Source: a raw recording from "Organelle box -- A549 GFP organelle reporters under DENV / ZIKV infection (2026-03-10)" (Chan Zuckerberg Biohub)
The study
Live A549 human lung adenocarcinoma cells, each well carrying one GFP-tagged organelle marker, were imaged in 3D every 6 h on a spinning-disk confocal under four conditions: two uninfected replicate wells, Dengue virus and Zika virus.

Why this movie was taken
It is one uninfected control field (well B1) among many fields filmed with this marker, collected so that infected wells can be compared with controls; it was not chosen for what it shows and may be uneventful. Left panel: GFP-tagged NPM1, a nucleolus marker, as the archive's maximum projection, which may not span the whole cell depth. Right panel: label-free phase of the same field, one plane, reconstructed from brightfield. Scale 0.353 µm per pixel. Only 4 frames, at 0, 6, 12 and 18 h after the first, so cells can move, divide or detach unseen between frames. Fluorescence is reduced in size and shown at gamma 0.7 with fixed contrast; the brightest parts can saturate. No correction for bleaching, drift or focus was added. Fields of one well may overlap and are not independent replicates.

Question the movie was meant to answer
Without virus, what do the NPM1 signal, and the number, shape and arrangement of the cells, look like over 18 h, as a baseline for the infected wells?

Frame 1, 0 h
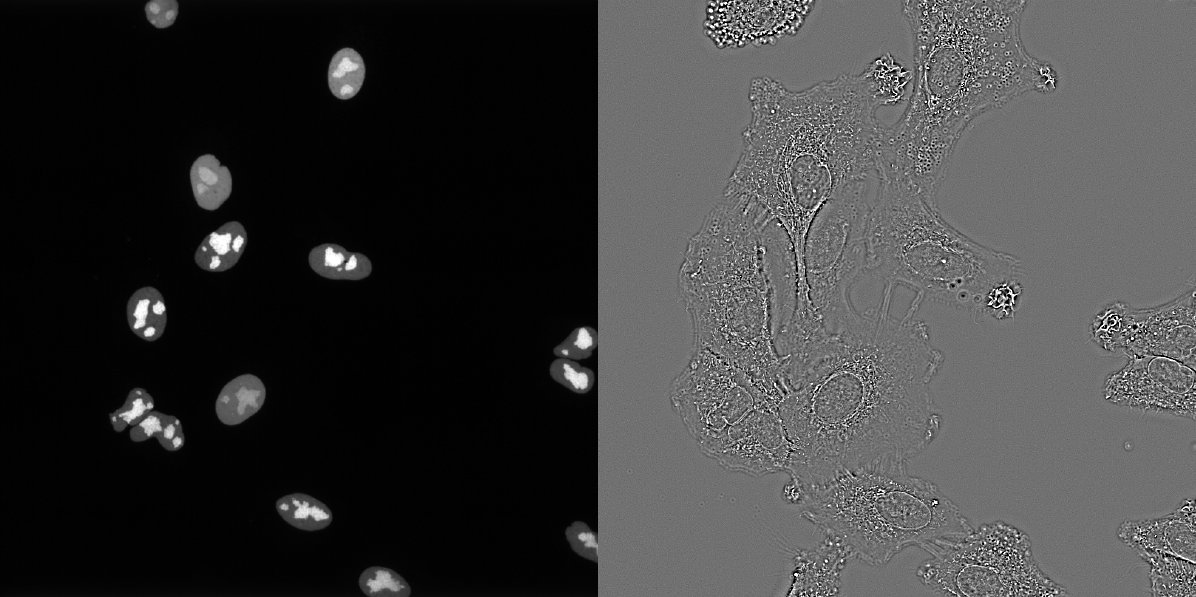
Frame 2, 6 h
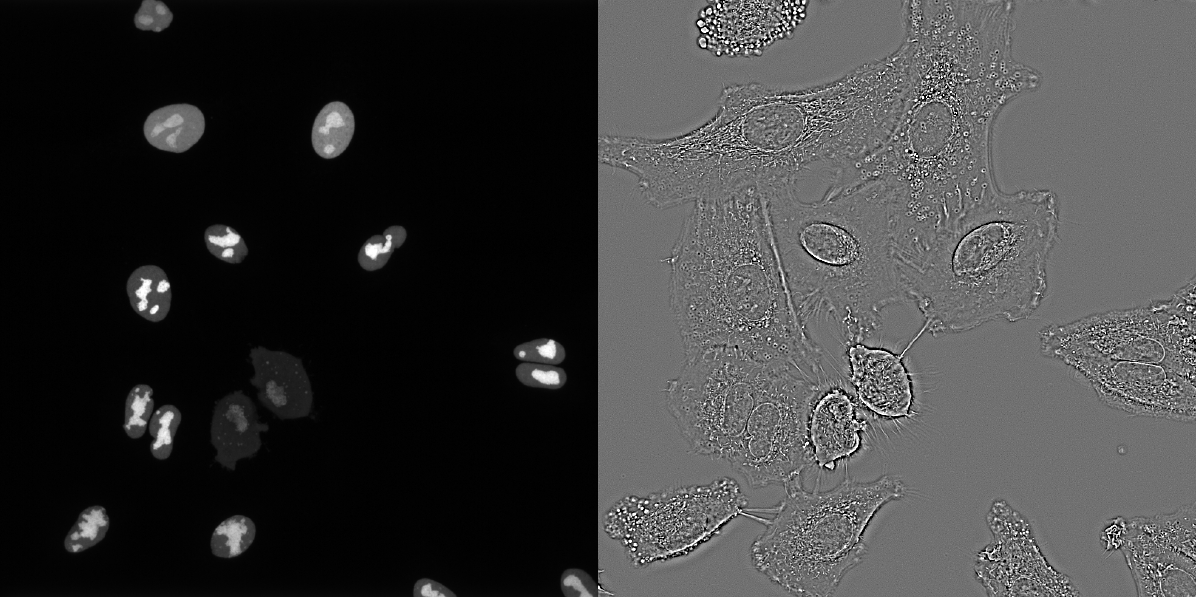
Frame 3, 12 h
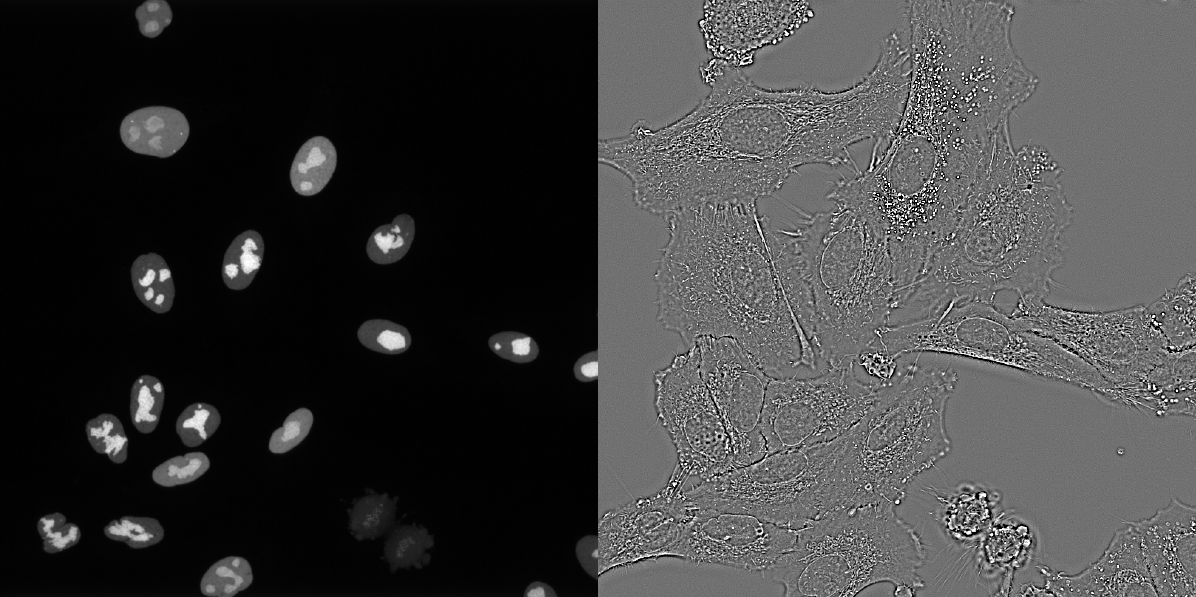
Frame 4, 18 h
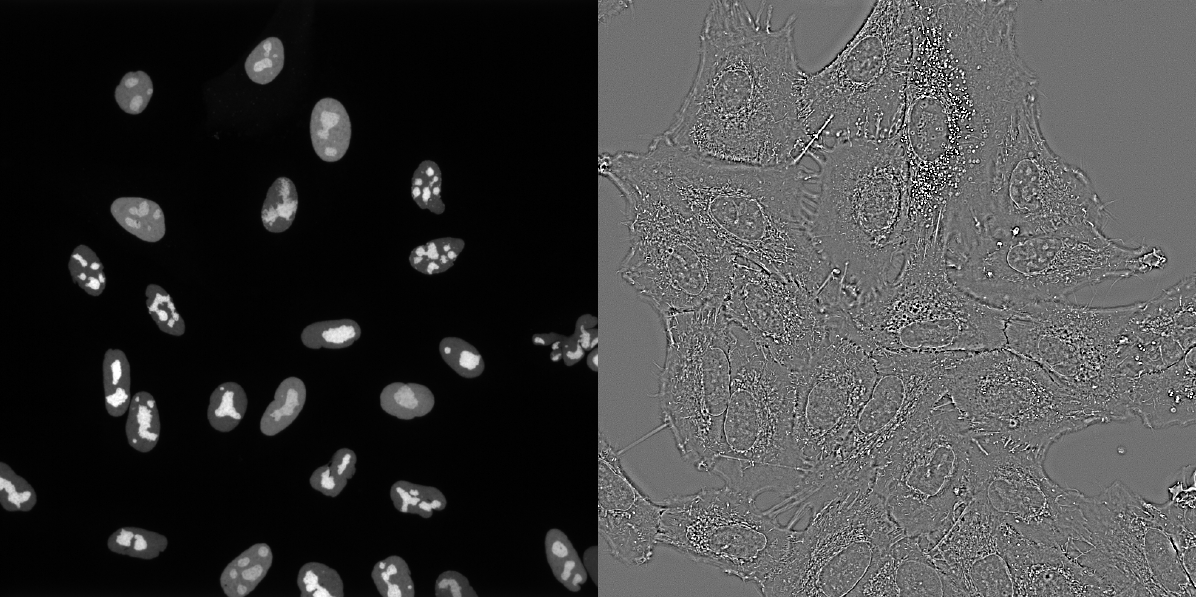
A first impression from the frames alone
A low nucleolar/high nucleoplasmic NPM1 state persists for 18 h and seems to pass through a division. Seen: some nuclei hold a brighter nucleoplasm and nucleoli only about twice as bright, while neighbours concentrate NPM1 several-fold. The vesicle-rich cell and the rounded edge cell keep this pattern in all four frames. The oval nucleus has it at 0 h, and its presumed daughters have it at 12 and 18 h. Known: NPM1 disperses in mitosis, so partitioning must be re-established after division. Inference: a lasting lineage property fits better than cell-cycle stage. Candidates are clonal differences in tagged alleles, NPM1 modification or rRNA synthesis. Dimmer nucleoli argue against extra reporter alone. Pooling such cells in infected wells could mimic a viral effect.

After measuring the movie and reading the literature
Two stable kinds of NPM1-GFP nuclei in one culture
In this GFP-tagged A549 line the nucleolar protein NPM1 is either about five times or only about two times brighter in nucleoli than in the rest of the nucleus, and 85 of 89 tracked nuclei kept their type between frames; whether the type is inherited at division, and why it exists, is not settled.

The test that mattered most, following the named division, did not settle in favour of the reader. The mother is low and her dividing pair is caught at 6 h, but the two nearest nuclei at 12 h are one low and one high; the second low nucleus is farther off. Six-hour gaps leave both assignments open. The mechanism is untested.

What is seen is still clear. NPM1 normally concentrates in nucleoli. In this tagged line, nuclei fall into two groups, with nucleoli about 1.9 or about 4.8 times brighter than nucleoplasm; 5 of 318 nucleus-frames lie between 2.5 and 3.0. The split survives tests for saturation and display gamma, and neighbours in the same image differ. A projection that missed nucleoli would not brighten the nucleoplasm, though the 3D stack was not available.

The type is stable: 131 of 135 clear links, or 85 of 89 tracked nuclei, keep it; field composition alone predicts about 74 links. All 13 nuclei followed for 18 h are constant. Two of the four exceptions are an early-G1 cell and a scoring error; two remain unsettled. Both types occur in all six fields opened, infected or not.

Inheritance is suggested only. With a located mother, 2 of 3 divisions give two nearest nuclei of her type (low in A1_13, high in A1_4). Over all seven dividing pairs with a later frame, nearest nuclei agree in five. Like cells cluster at 0 and 12 h but not significantly at 18 h.

Reporter amount does not explain the main split: at matched mean GFP, ratios are still 2.0 and 5.0. Against full independence, the four brightest nucleus-frames, from two Dengue-field cells, are all low, and mean GFP is slightly lower in low nuclei in four of six fields. Cell-cycle stage is unlikely given 18 h constancy; a just-divided high pair becomes fully high within 6 h.

My preferred explanation, inferred, is a mixed tagged population making different NPM1 fusion products. GFP-B23.1 is mainly nucleolar while B23.2, lacking the C-terminal 35 residues, is in both compartments (PMC3902904). Cells with dim whole-cell GFP in one field fit a mixed line, or are sick. A lasting cell-state difference with one reporter remains possible. The record does not describe the tagging.

Practical point: low nuclei make up about 18% to 58% of uninfected fields, so average NPM1 ratios could shift by sampling alone; infected and control cells should be compared within type.

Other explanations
Slow or heritable cell-state difference with one identical reporter (NPM1 modification, rRNA synthesis): about 22%. For: same persistence; nucleolar phase contrast slightly weaker in low nuclei (4.6 against 5.3, p=0.03, not independent). Against: sharp modes, few intermediates.
Reporter amount: about 6%. For: the four brightest nucleus-frames (two cells, DENV7, mean >450) are all low, 1.5-1.8, including one without saturation; mean GFP differs between classes in 4 of 6 fields (lower in low nuclei), and total differs in two, in opposite directions. Against: at matched mean the split remains, and low nucleoli are dimmer (496 against 737).
Cell-cycle stage: about 5%. Against: 13 of 13 nuclei constant over 18 h; an early-G1 high pair rises from 2.7-2.9 to high within 6 h. For: area is larger in low nuclei in B1_11 and ZIKV9, but smaller in B1_0.
Nucleolar stress or light damage: about 5%. Against: known release is acute (PMC5133708), whereas this is present at the first frame and stable.
Focus, projection, saturation, gamma: about 2%. Neighbouring nuclei in one image differ in all frames. A projection missing the nucleolar plane would dim nucleoli but not raise nucleoplasm about 1.7-fold (148 to 251). Not testable on the 3D stack.

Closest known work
Nearest opened: PMC3902904. EGFP-Flag-B23.1 is mainly nucleolar, B23.2 (lacking the C-terminal 35 residues) is in nucleoplasm and nucleolus, B23.3 mostly nucleolar with clear nucleoplasm. Same: two localisation patterns depending on the tagged product. Differs: separate transient transfections in HeLa; no mixed line or tracking in the passages read. Left as new: two classes within one tagged line, stable over 18 h.
PMC5133708 (opened): oxidation releases EGFP-NPM1 to nucleoplasm; similar look, but acute and induced.
PMC11098740 (opened at keyword passages): pooled tagged lines; notes cell-cycle heterogeneity and compound effects on NPM1; no two-state NPM1 in passages read.
PMC11347172 (opened at keyword passages): shuttling assay with stable NPM1-mCherry HeLa; no bimodal NPM1 in passages read.
PMC5707013 (abstract only): splice variant R2 lacks the nucleolar localisation domain.
PMC5827731, PMC6265330, PMC13663732 (abstracts only): NPM1 phase separation and phosphorylation.

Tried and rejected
The claim that no sisters disagree was dropped: 2 of 7 nearest pairs are unlike. Two further putative inherited intermediate ratios (3.4 to 3.9/4.3 in A1_4; 4.0 and 3.6 to four nuclei of 3.5-3.9 in A1_13) are not counted because no mitosis was caught. The pooled neighbour test (270 of 393) was replaced by per-frame tests because frames repeat cells. The high-class slope (0.31) is not interpreted because bright nucleoli saturate. Frame number did not explain the split. Dengue frame 2 is dim and fell below the filter. No viral effect was tested.

